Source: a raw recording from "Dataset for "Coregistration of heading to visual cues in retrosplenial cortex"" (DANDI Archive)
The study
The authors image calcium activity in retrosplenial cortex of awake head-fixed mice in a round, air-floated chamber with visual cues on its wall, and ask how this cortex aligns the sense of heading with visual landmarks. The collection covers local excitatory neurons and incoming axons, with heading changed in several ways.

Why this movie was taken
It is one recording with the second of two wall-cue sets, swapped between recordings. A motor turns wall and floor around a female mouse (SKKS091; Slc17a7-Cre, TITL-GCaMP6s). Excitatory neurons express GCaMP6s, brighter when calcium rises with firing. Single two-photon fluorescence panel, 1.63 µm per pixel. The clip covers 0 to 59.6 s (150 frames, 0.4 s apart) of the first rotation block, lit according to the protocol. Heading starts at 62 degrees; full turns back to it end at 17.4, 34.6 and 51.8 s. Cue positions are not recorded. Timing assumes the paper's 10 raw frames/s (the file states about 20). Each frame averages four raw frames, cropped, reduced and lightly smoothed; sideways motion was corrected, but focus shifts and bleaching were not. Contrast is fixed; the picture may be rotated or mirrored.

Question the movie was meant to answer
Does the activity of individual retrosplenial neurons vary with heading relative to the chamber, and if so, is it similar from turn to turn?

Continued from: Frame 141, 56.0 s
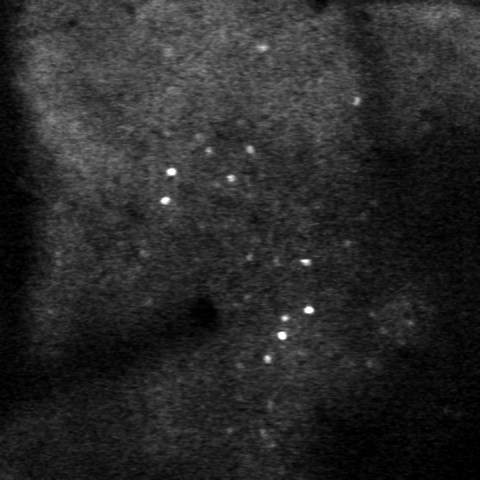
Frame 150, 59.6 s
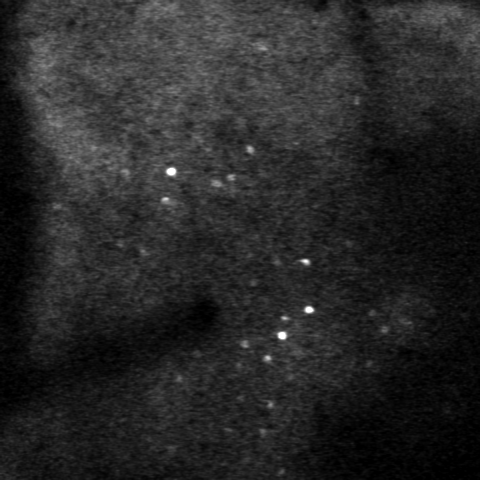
The pair's lower member is ending another active period. It holds its signal until about 57.2 s, then dims steadily to a weak spot by 59.6 s, as slowing spikes and calcium clearance would produce. Earlier turns place the start of this decline near 54–55 s, so it is roughly 2–3 s late, in keeping with its late onset. The whole active period seems shifted, perhaps by arousal or changing input. Its rebrightening, expected around 58–60 s, has not begun.

Beside the pair, on the cluster side, a neuron becomes clear by 57.6 s as its neighbour slowly fades, fitting the rise predicted for 57.5–58.5 s. The other cells that rose at 40.4–41.2 s, near the vessel's blunt end, along the edge and beside that neuron, do not return, so most of that episode was not heading-locked. The upper member strengthens from 57.2 s, roughly as after its earlier dips, and the far-side cell stays bright. The cell beside the vertical shadow fades, and one between cluster and vessel shadow emerges at 59.2 s.

Overall, a few neurons repeat with chamber heading, the far-side cell most clearly; most, like the lower member and the midway cell, do not repeat reliably. Heading and direct cue responses remain inseparable here.

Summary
Excitatory retrosplenial neurons receive visual and head-direction input, and here GCaMP6s reports their firing as wall and floor turn around a fixed head. Small, changing groups of neurons fire in bursts, then fade over seconds as calcium clears. Many bursts ride on shared rises of the neuropil, near 1.6, 12.8, 20.8, 29–32 and 41 s. The cell on the far side of the bright pair is the most regular: it rises at about 2.7, 20.6, 38.0 and 54.1 s, once per turn. The pair's lower member is low near 6.8, 10.0 and 15.2 s on turn one and, similarly, near 23.6, 27.2 and 33.6 s on turn two. Turn three breaks that pattern. A focus shift at 38.8–40.0 s dims many cells at once and adds others; afterwards the lower member stays bright until about 48.4 s. It is faint at 52.0 s, intense at 54.8 s, and weak again by 59.6 s.

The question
Partly. Individual neurons clearly change activity during rotation, but few do so alike from turn to turn. Of about 50 modulated cells, four keep a similar profile over all three turns (mean correlation 0.6–0.8): the far-side cell, the small cell beside the pair, one beyond the pair and one below the cluster. The far-side cell is the best candidate, with onsets within 20–25 degrees on four passes, though its third response is weaker, brief and overlaps the focus shift. Four in 50 is close to the number expected by chance at the 5% level, so the evidence is suggestive; tetrode recordings in mice found about 12% of retrosplenial units to be head-direction cells [PMC10932540]. The lower member matches well between turns one and two (0.62) but not on turn three (−0.43 with turn one). The midway neuron, edge cells and the cell touching the cluster core do not repeat reliably. Heading and cue responses are inseparable.

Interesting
1. Late in turn two, several cells that fired together at 12–14 s return together one to two seconds late, and the lower member's next recovery is about 2 s late. A drifting internal heading estimate or a shared arousal rhythm could do this. The lower and midway cells follow the neuropil (correlations near 0.48 and 0.42), which favours shared state, while the far-side cell does not (−0.06). Many more turns, at several speeds and with pupil tracking, would test this.

2. Aligned cells and fine processes appear during the focus shift at 39–40 s, and neuropil then reaches its highest level, at 41 s. Movement-related firing could contribute, but a plane change is at least as likely for the brief signals; the burst in the cell touching the cluster core, which outlasts the shift by seconds, is more probably real. A calcium-independent structural marker, with volumetric imaging and treadmill recording, would separate them.

3. The upper member and cluster core stay bright and saturate the display. Around its edges, where the display is not saturated, the upper member dips near 3.5, 21.5 and 56 s, about one turn apart or a multiple of it; a fourth dip near 39 s coincides with the focus shift. This could be weak heading modulation of a highly active cell, but over the whole trace the repeat is not better than chance. Unclipped raw traces with targeted electrical recording would decide.

